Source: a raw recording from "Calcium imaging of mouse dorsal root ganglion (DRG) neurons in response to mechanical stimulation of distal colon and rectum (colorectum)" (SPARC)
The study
The authors keep T12 to S1 ganglia connected to the colorectum ex vivo, stimulate the colorectum mechanically and then chemically, and map which sensory neurons respond and in which ganglia.

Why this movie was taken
It is one of many recordings collected ganglion by ganglion and stimulus by stimulus. It shows the S1 DRG of mouse 20200320 (male, 22.8 weeks, zymosan group). VGLUT2 sensory neurons express the calcium sensor GCaMP6f (brighter when calcium rises). From the file name, the stimulus is probably graded colorectal distension (15 to 60 mmHg); onset times are not recorded. Only a small share of a ganglion's neurons serve the colon. Top: widefield fluorescence, reduced in size. Bottom: same field, aligned, each spot's rise over its baseline relative to its surroundings (black none, white 4%), lightly smoothed. This hides whole-field changes; movement, focus shifts or debris can light it up, and rings or crescents are probably dust on the optics. The movie has 175 frames labelled 0 to 34.8 s, one in 12 of 2100, so brief events can be missed. Scale is not recorded, and the record's pixel size and frame rate do not fit this file.

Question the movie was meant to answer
Do any neurons in this ganglion change their calcium signal during the recording, and if so which and when?

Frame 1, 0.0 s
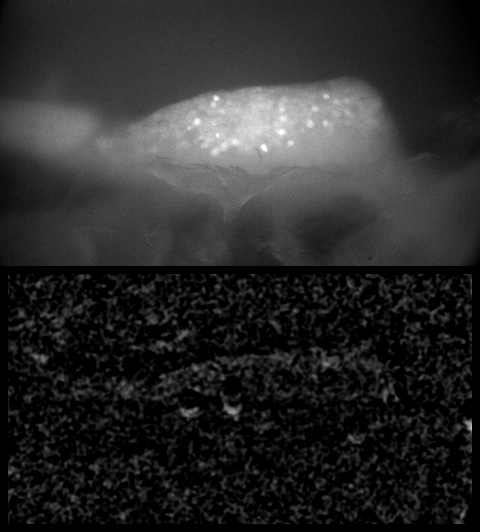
The S1 dorsal root ganglion houses the cell bodies of sensory neurons whose single axon splits, one branch running to the periphery, here including the colorectum, and the other toward the spinal cord. Colorectal stretch normally opens mechanically gated channels in the afferent endings. Spikes then travel to the ganglion and can invade the soma, where voltage-gated calcium channels open, so GCaMP6f should brighten abruptly and fade over about a second or more once firing stops. The experiment probably distends the colorectum in steps to find which somata respond; pelvic-nerve afferents are known to reach lumbosacral ganglia, but only a few cells should serve the colon.

At the start, the ganglion appears as an elongated mound of tissue, with a blurred bright band at one end that is probably its nerve or root. A few dozen round somata stand out above a diffuse glow from out-of-focus neurons and fibres. Their steady brightness could reflect strong sensor expression, high resting calcium or a damaged cell, so it is not evidence of firing. The rise map shows no convincing soma-shaped signal: the two crescents in the ganglion's territory sit against dark patches, suggesting dust or displacement. The ganglion therefore looks at rest, with no identifiable responder yet.

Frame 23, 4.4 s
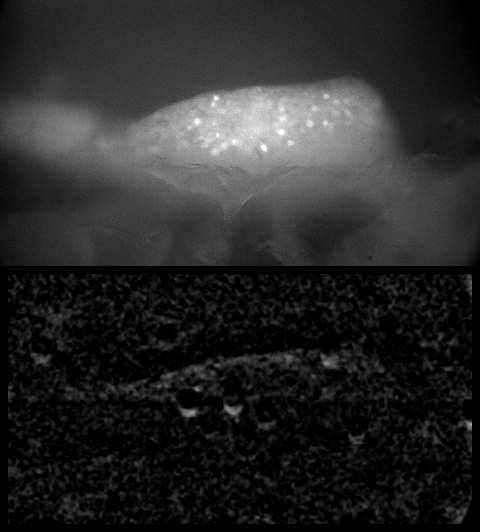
The clearly visible somata remain at rest, but one soma-sized patch beyond them, near the ganglion's narrow end, behaves much like a firing neuron. It rises by about 4% of its local brightness between 1.6 and 2.2 s and fades over about a second. That abrupt rise and slower decay is what GCaMP6f reports when a short spike burst lets calcium in; in ex vivo ganglia the signal usually returns to baseline within 1-2 s [PMC6513768]. The tissue is still throughout, so movement does not explain it. The patch lies against a blurred round body and is probably an out-of-focus soma. Nothing marks a stimulus here, so this is probably spontaneous firing, and one event is only a candidate.

The other somata keep their steady glow, so either the colorectal stimulus has not begun or it has not driven enough firing in them to be detected. The rise map supports the earlier dust reading: the two crescents stay in place, and fainter copies with the same dark-above, bright-below pattern lie outside the ganglion, where no DRG somata are expected. The small patch within the upper margin, close to a bright soma, was there from the start and has no clear onset, so it is at most a cell to watch.

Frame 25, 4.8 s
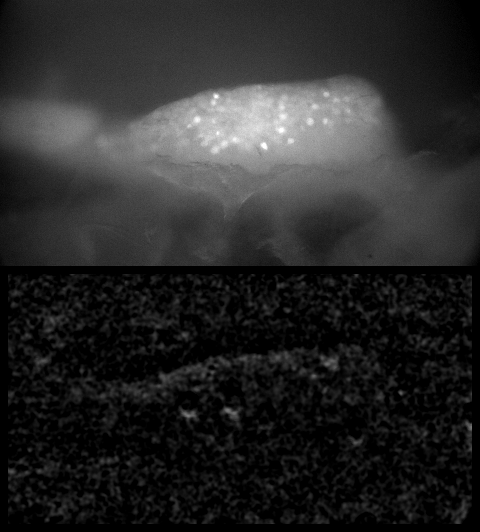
The ganglion moves as a whole in this interval, but none of its neurons shows a convincing calcium response. The somata and the surrounding tissue shift together by a small step between 4.6 and 4.8 s, keeping their spacing and brightness, whereas firing would brighten individual cells in place. The distending colorectum could be tugging on its attached nerves, but bath flow or contraction of the gut could do the same, so the shift cannot be taken as stimulus onset.

The two crescents and their dark partners shrink together with that step, as do the copies outside the ganglion. This strengthens the dust reading: fixed marks cancel better when the tissue sits nearer its baseline position. Their fading is therefore not calcium being cleared from neurons.

The patch beside a bright soma near the upper margin persists without a clear rise. A fainter speck just below it, near another soma, barely exceeds the noise, so neither yet counts as a responder.

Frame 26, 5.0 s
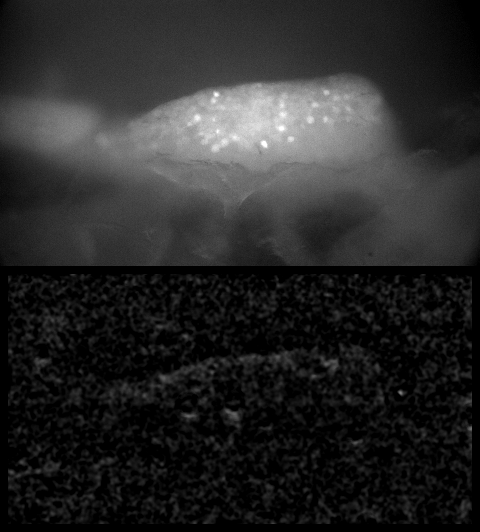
The pull on the ganglion continues and speeds up, with no convincing sign that any of its neurons has fired. The somata and ganglion outline shift together by about a quarter of a soma width toward the ganglion's upper margin, slightly more than in the previous 0.2 s, keeping their spacing and relative brightness. Calcium entry would instead brighten individual cells in place. Tissue below the ganglion moves much the same way, so a pull on the whole preparation is more likely than a change within the ganglion. Colorectal distension tugging on the nerves remains possible, but the movement alone cannot identify the stimulus.

The two crescents thin or change shape with this step, as expected of fixed dust. The patch beside the bright soma near the upper margin persists without a clear rise, and the speck below it remains weak. A small spot beyond the ganglion's far flank is slightly stronger, but it is smaller than the somata and matches no visible cell, so it is probably debris or an optical mark.

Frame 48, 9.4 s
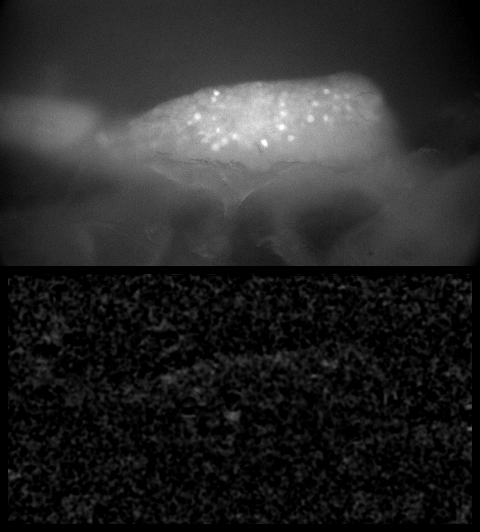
The sensory neurons still show no convincing calcium response while the ganglion is carried further and then partly back. The somata and ganglion outline move together toward the upper margin by 5.8 s, stay near that position through 8.6 s, and have partly returned by 9.4 s. The cells keep their spacing and relative brightness, so the preparation is probably being pulled and released elastically. Gut contraction, distension or bath flow could each do this, and the movement alone cannot identify which.

The two crescents flip to dark-below, bright-above during the excursion and nearly cancel on the return, as do their copies outside the ganglion. Calcium in a soma would not reverse sides with tissue position, so this is strong evidence for fixed dust. The small patch left beside one mark is therefore not a credible cell.

The patch near the upper margin that I had been watching fades during the excursion and is only faint at 9.4 s, so displacement now explains it better than firing.

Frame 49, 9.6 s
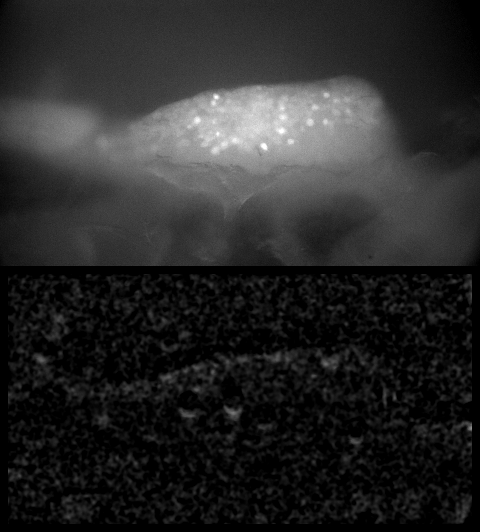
The ganglion completes its rebound in this interval, and none of its neurons shows a convincing calcium response. The somata, ganglion outline and connective tissue beneath shift together away from the upper-margin side by about half a soma width in 0.2 s. The cells keep their spacing and relative brightness. This quick, shared return fits elastic recoil as a pull on the preparation eases, perhaps from the gut or its nerves, but it does not reveal whether distension has started or stopped.

The two crescents regain their original dark-above, bright-below pattern, as do the copies outside the ganglion, so the pattern has now reversed and reversed back with tissue position. The patch beside the bright soma near the upper margin also returns, together with the weak band along that margin. Its disappearance and return track displacement, which further weakens the case for firing, although a small calcium change hidden beneath the movement cannot be excluded.

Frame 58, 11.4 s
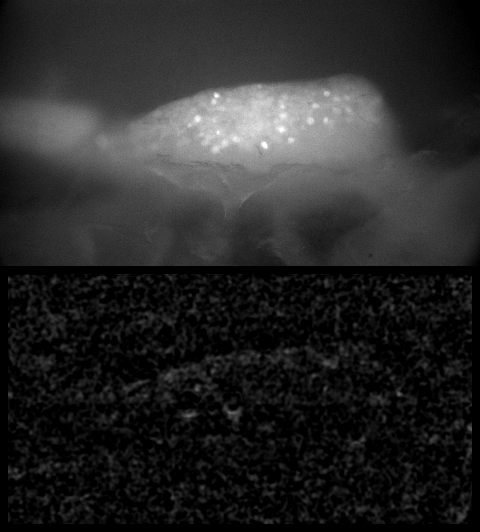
The patch near the narrow end brightens while the ganglion rests, the second sign of firing from this place. It rises gradually from 9.6 s, is brightest between 10.4 and 11.0 s at about 2% above its usual level, and fades toward 11.4 s. It is about as wide as a soma and lies on the same piece of tissue as the 2.2 s event. Position does not explain it, because the tissue was equally placed at 4.4 s and the patch was then dark. A recurring calcium rise in an out-of-focus neuron is therefore the best reading, although nothing links it to colorectal stretch.

The ganglion settles slightly farther from its baseline position over about a second and then starts back toward its upper-margin side, with no response in the clearly visible somata. The somata, outline and connective tissue shift together by a small step between 11.2 and 11.4 s, so another pull on the whole preparation has begun. The two crescents, the upper-margin band and the patch beside its bright soma strengthen through 10.8 s and weaken with the step, so displacement remains the better explanation for them. A small speck beside the left crescent shows no clear onset or decay, and its neighbouring soma does not visibly brighten.

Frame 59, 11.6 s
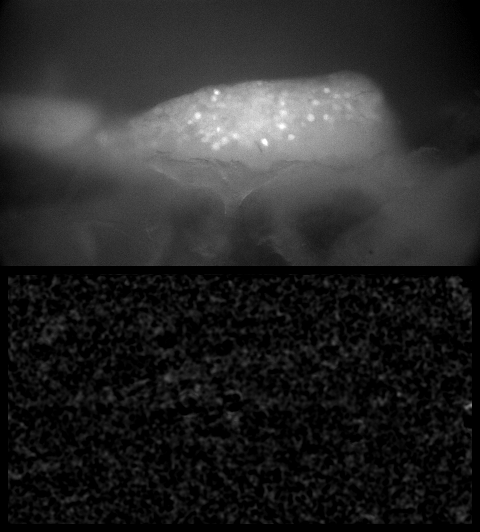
The ganglion continues its move back toward the upper-margin side, and still no sensory neuron shows a convincing calcium response. The somata, outline and underlying connective tissue shift together by slightly under half a soma width in 0.2 s, and the cells keep their spacing and relative brightness. This second pull resembles the earlier one and suggests the attached tissue is being tugged repeatedly, perhaps by gut contraction or handling of the preparation, but it does not show when distension occurs.

As the tissue nears its baseline position, the crescents almost cancel and the upper-margin band disappears, along with the patch beside its bright soma. That patch has now faded with displacement again, so it can be set aside as a responder. The speck near the bright soma by the left crescent is weaker too and the soma itself does not brighten, making movement likelier than calcium entry there. A faint patch toward the ganglion's left flank was already present at 11.4 s and has no clear onset.

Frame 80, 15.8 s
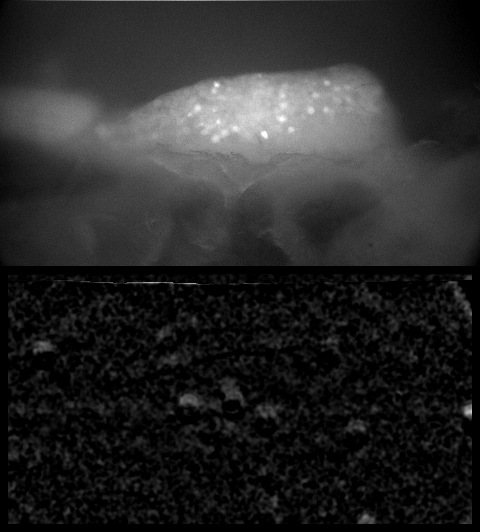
A presumed neuron near the narrow end brightens again late in this second pull, while the clearly visible somata show no convincing calcium response. The patch there rises by 14.8 s to about 3% above its usual level and decays over roughly a second. It stays on the same piece of tissue although the ganglion has been carried well away from its earlier position, so fixed dust cannot be the cause. Similar rises came with the tissue at rest, so this one is probably ongoing activity rather than a response to the pull.

The somata, outline and connective tissue below move together toward the upper-margin side, fastest early and then creeping further, reaching about a soma width from their 11.6 s position. A quick shift followed by slow creep would suit soft tissue yielding to a sustained pull, possibly gut contraction or distension, but with no pressure record this is a guess.

The two crescents return by 12.4 s as bright-above, dark-below, the same reversed pattern as in the first excursion, with matching marks outside the ganglion. The patch above the right crescent appears and weakens with it and matches no distinct soma, so it is not a credible responder. At 15.8 s these marks weaken although the tissue has not moved back, probably because the map blends neighbouring times, so this is not calcium clearance.

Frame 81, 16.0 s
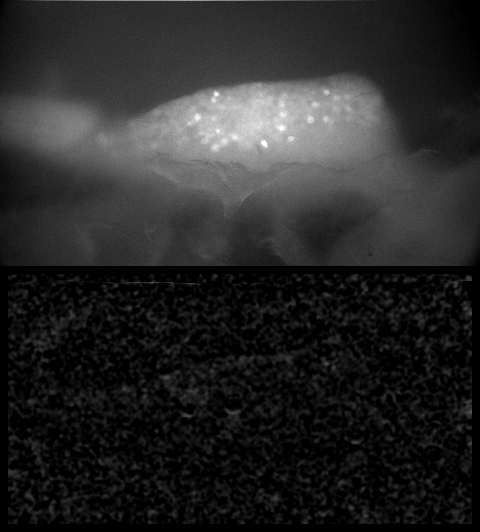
The ganglion springs back from its second pull, and still no sensory neuron shows a convincing calcium response. Somata, outline and underlying connective tissue move together by slightly more than a soma width in 0.2 s, away from the upper-margin side, with spacing and relative brightness preserved. The somata also look crisper, so their softness at 15.8 s was probably movement or focus rather than a change in the cells.

Both pulls now share a time course: a quick start, several seconds of displacement, then abrupt recoil, with the two recoils about 6.4 s apart by the labels. This hints at a repeating drive, perhaps gut contractions, repeated distension or a perfusion pump, though two cycles cannot establish a rhythm.

The crescents are again thin, dark-above and bright-below, and the upper-margin band returns faintly, both as expected from tissue position. The weak haze above the left crescent outlines no distinct soma and is not a responder.

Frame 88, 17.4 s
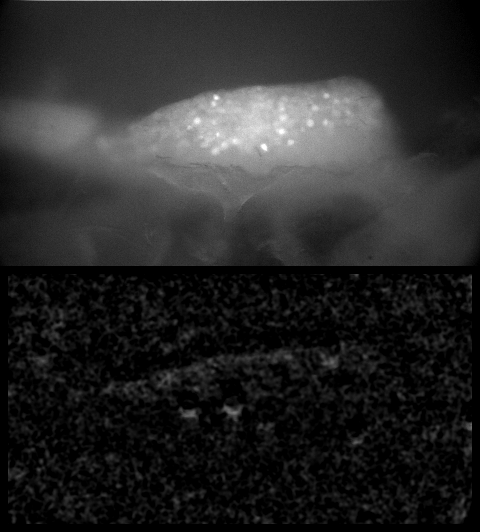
The ganglion keeps relaxing after its second pull, with no convincing calcium response in any sensory neuron. The somata, outline and connective tissue move together away from the upper-margin side by about a quarter of a soma width by 16.2 s and by about half in all by 17.4 s, ever more slowly. So the recoil was not complete at 16.0 s, and its fast phase gives way to a creep lasting more than a second. The cells keep their spacing and relative brightness. This suits a viscoelastic tissue settling passively after a pull is released.

The upper-margin band, the patch beside its bright soma and the thicker dark-above, bright-below crescents all return with this displacement, as they did after the first recoil. The patch has now tracked position over two cycles, supporting its rejection as a responder.

All these marks weaken slightly at 17.4 s although the tissue has not yet turned back. The map seems to blend neighbouring times, so the next pull is probably about to start, some 6 s after the last one began. That strengthens the case for a repeating mechanical drive, but its source remains unknown.

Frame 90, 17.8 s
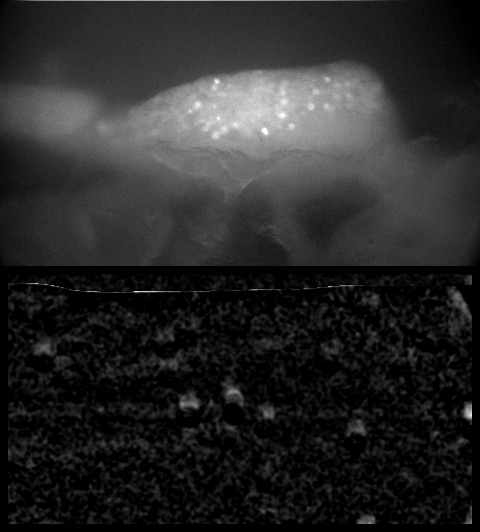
The ganglion is caught in a third pull toward its upper-margin side, and no sensory neuron shows a convincing calcium response. Somata, outline and connective tissue move together by over half a soma width by 17.6 s and more than a full width in the next 0.2 s, with spacing and relative brightness kept. This confirms the onset suspected at 17.4 s, a little over 6 s after the second pull began. A recurring mechanical drive is now likelier, though gut contraction, repeated distension and a pump all remain possible. Cell edges soften slightly, probably from motion or refocusing.

The crescents nearly cancel at 17.6 s and then flip to bright-above, dark-below, as in the earlier pulls, with copies outside the ganglion. The upper-margin band fades too. A new patch lies near the brightest soma, but it appears with the flipped marks and that soma does not visibly brighten, so displacement is the better explanation unless it outlasts the pull.

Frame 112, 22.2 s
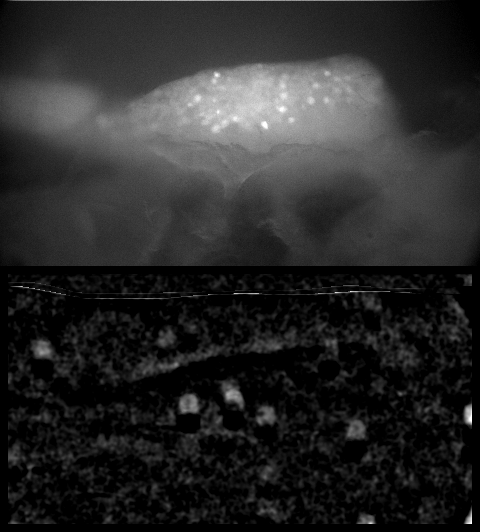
The third pull carries the ganglion farther toward its upper-margin side and holds it there, and still no sensory neuron shows a convincing calcium response. The somata, outline and underlying connective tissue move almost another soma width together. Only about a third of this comes by 18.6 s; the rest is slow creep that levels off near 21 s, with spacing and relative brightness kept. Creep toward a plateau suits soft tissue yielding to a constant load. Added to the earlier steps, this is the largest displacement so far, and each pull has exceeded the one before, so the load seems to be stepping up.

The thin flipped crescents fill into rounder patches with dark partners, as expected if tissue has moved farther past fixed dust. The patch near the brightest soma gains a dark partner too and holds steady without decay, so it can be set aside as another such mark.

The upper-margin band returns with a dark strip beneath it, so I should correct my earlier link to far-side rest: it appears at both extremes, probably because the ganglion tilts or deforms slightly as it moves.

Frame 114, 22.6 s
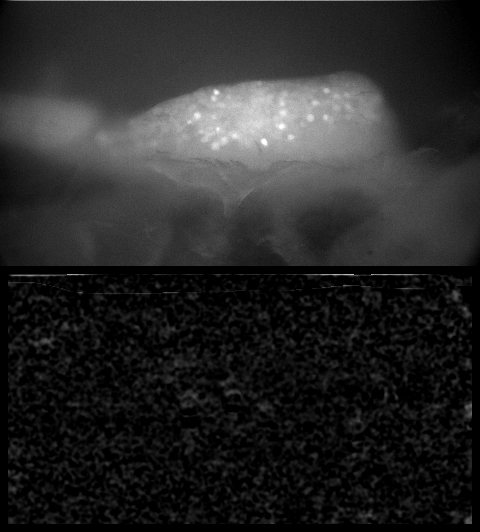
The ganglion springs back from its third and largest pull, and none of its sensory neurons shows a convincing calcium response. The somata, outline and underlying connective tissue move together away from the upper-margin side by roughly two soma widths in 0.4 s, faster in the second half, keeping their spacing and relative brightness. Three pulls have now each lasted nearly 5 s and carried the tissue about one, two and just over three soma widths. Graded colorectal distension in a similar ex vivo preparation used 5 s steps of rising pressure [PMC6513768]. Distension therefore explains the growing pulls better than a pump of fixed stroke, though gut contraction is not excluded.

The passage through baseline position is also informative. The patches inside and outside the ganglion shrink and all but vanish together, including the one near the brightest soma and the upper-margin band, which confirms displacement as their cause. With that clutter gone, a neuron that had fired strongly late in the pull should still glow, because GCaMP6f fades more slowly than this. No soma-shaped signal remains, although weak or brief responses could be missed.

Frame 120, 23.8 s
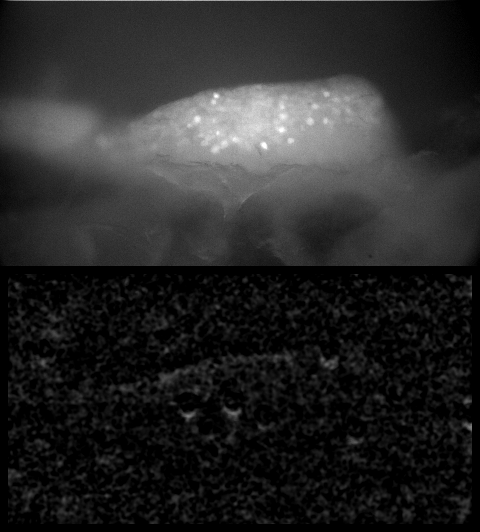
The ganglion creeps through the end of its third recoil to the far side of its baseline position, and still no sensory neuron shows a convincing calcium response. Somata, outline and connective tissue move together by about another half a soma width. A third of this comes by 22.8 s and the rest spreads over the next second, slowing as it goes. Spacing and relative brightness are kept, so this is again passive tissue relaxing after a pull is released.

The dark-above, bright-below crescents, the upper-margin band and the patch beside its bright soma return as the tissue settles. That patch has now returned after all three recoils without its soma visibly brightening, so position explains it better than firing.

If these pulls come from the gut, they evoke no detectable calcium rise in the clearly visible somata. The colon-serving cells may be few, out of focus or insensitive to this stretch.

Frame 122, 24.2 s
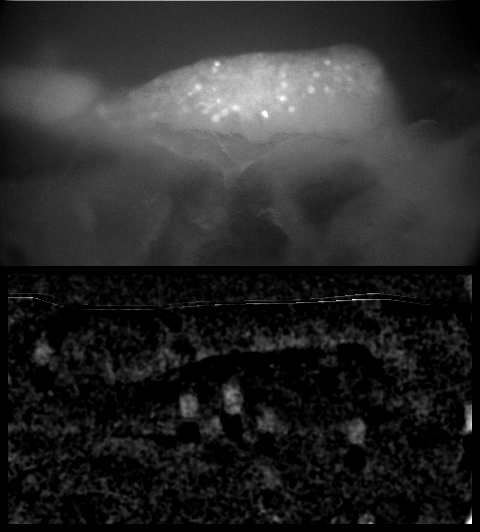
The fourth and by far the largest pull now carries the ganglion toward its upper-margin side, and no sensory neuron shows a convincing calcium response. Somata, outline, nerve or root, and underlying connective tissue barely move by 24.0 s, then jump together by about four soma widths in the next 0.2 s. The cells keep their spacing and show no selective brightening. Some somata and the tissue below look softer, probably from motion or a change in depth.

Pulls have now begun near 4.6, 11.2, 17.5 and 24.0 s, about 6.5 s apart, and each has been larger and faster than the last. A stimulus raised in steps, such as graded distension, would do this; a pump or gut rhythm would need to strengthen by chance.

The paired marks become soma-sized bright patches with separate dark partners, including pairs outside the ganglion. They appear with the jump, so this is fixed dust crossed by displaced tissue, and the new line above the ganglion is an alignment edge. Small calcium responses could be hidden here.

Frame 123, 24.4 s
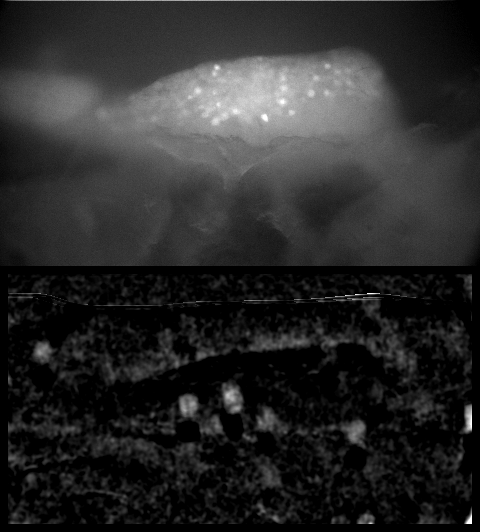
The ganglion partly rebounds after its large jump, and still no sensory neuron shows a convincing calcium response. Somata, outline, nerve or root, and underlying connective tissue all slip back about half a soma width, with spacing kept, while most of the fourth displacement remains. In earlier pulls the tissue crept farther after the quick start, so this one probably overshot and is relaxing elastically, or the drive has already begun to ease.

The somata look slightly crisper together, including the brightest one, which suggests less motion blur or better focus rather than calcium entering one cell.

The bright patches stay put on the tissue while their dark partners shift slightly toward them. This fits dust that shades the tissue: bright where the shadow lay at baseline, dark where it lies now. Such patches can therefore look soma-sized and steady without any neuron firing, and weak responses beneath them would be hidden.

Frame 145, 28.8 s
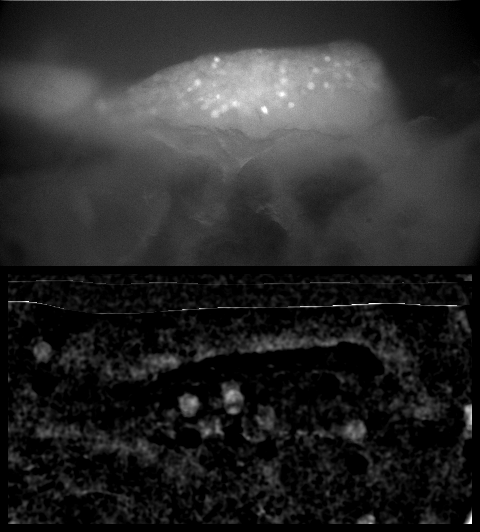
The fourth pull is sustained, and a patch near the narrow end brightens during it while the clearly visible somata show no convincing calcium response. The patch reaches almost 4% above its usual level at 26.8-27.0 s and fades within a second. The tissue barely moves over that second, so firing in a presumed out-of-focus neuron fits better than displacement. This place has also brightened before and between pulls, so the event cannot be credited to stretch.

After the brief slip at 24.4 s, the somata, outline and underlying connective tissue move together about another soma width toward the upper-margin side. About half comes by 25.2 s and the rest as slowing creep through 28.8 s. My suggestion that the drive had begun to ease was therefore wrong: the slip was a brief rebound, followed by the same creep seen in earlier pulls.

The bright patches inside the ganglion stay fixed for over four seconds without the fading expected after a burst, as do the pairs outside it, so dust remains the better explanation. By 28.8 s one patch gains a bright lower rim and the one near the brightest soma becomes partly hollow. This probably reflects imperfect alignment or a small depth change, since that soma does not visibly brighten. Weak responses could still be hidden.

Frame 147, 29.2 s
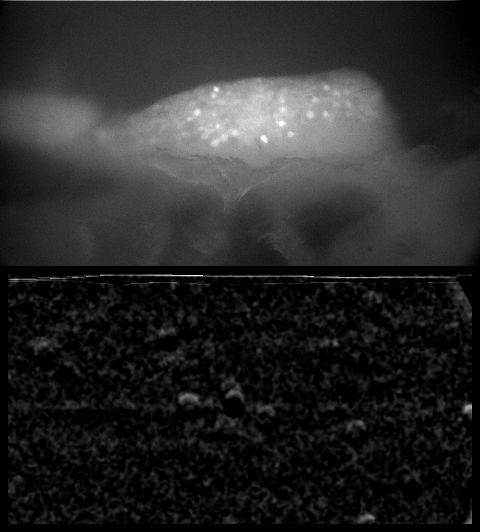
The ganglion springs back from its fourth and largest pull, and still no sensory neuron shows a convincing calcium response. Somata, outline and underlying connective tissue move together by nearly four soma widths by 29.0 s, then only about half a width more by 29.2 s, with spacing kept and no cell brightening selectively. The pull was held nearly 5 s, like the earlier ones, but carried the tissue more than five soma widths. Four equal holds of growing size match a stepped distension protocol of four pressures held 5 s each [PMC6513768], which now explains the movement better than a pump or gut rhythm. There is still no pressure record.

The upper-margin band vanishes and the patches collapse to thin bright-above, dark-below arcs, so the tissue is probably just short of its baseline position. No soma-shaped glow remains to suggest strong firing late in the pull. At 29.0 s the map still holds fading marks from the displaced position, suggesting that it blends neighbouring times. The rim and hollow at 28.8 s, which I attributed to alignment or depth, may therefore reflect the recoil's beginning.

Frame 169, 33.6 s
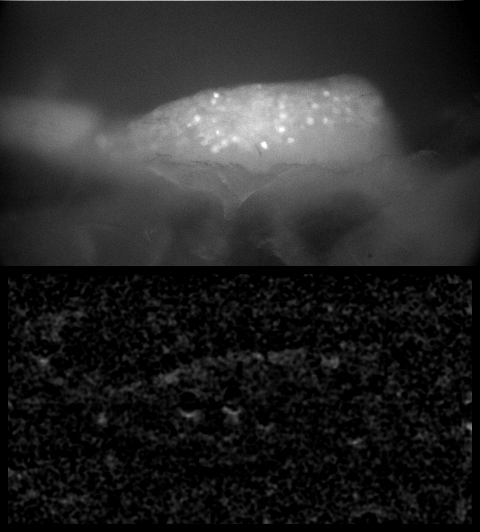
The ganglion relaxes from its fourth pull, and the patch near the narrow end brightens twice while the clearly visible somata stay steady. One rise of about 2% comes at 29.8-30.0 s as the tissue settles. A second begins abruptly at 33.2 s, when the tissue is almost still, and the patch is plain by 33.6 s. It is soma-sized and lies on the same tissue as the earlier events, so an out-of-focus neuron firing on and off remains the best reading. The second rise comes over four seconds after the last recoil, so it is unlikely to be a response to that pull.

Somata, outline and connective tissue move together by almost a soma width away from the upper-margin side, about half by 30.0 s and the rest as slowing creep, keeping their spacing and relative brightness. The crescents pass through near-cancellation to dark-above, bright-below, and the upper-margin band returns with the patch beside its bright soma, as after earlier recoils.

No fifth pull comes, although earlier rests lasted under two seconds. Four pulls and then a stop suit a finished series of distension steps. This long, quiet period also gives the clearest look at the focused somata, and none brightens and fades, although weak or brief activity could be missed.

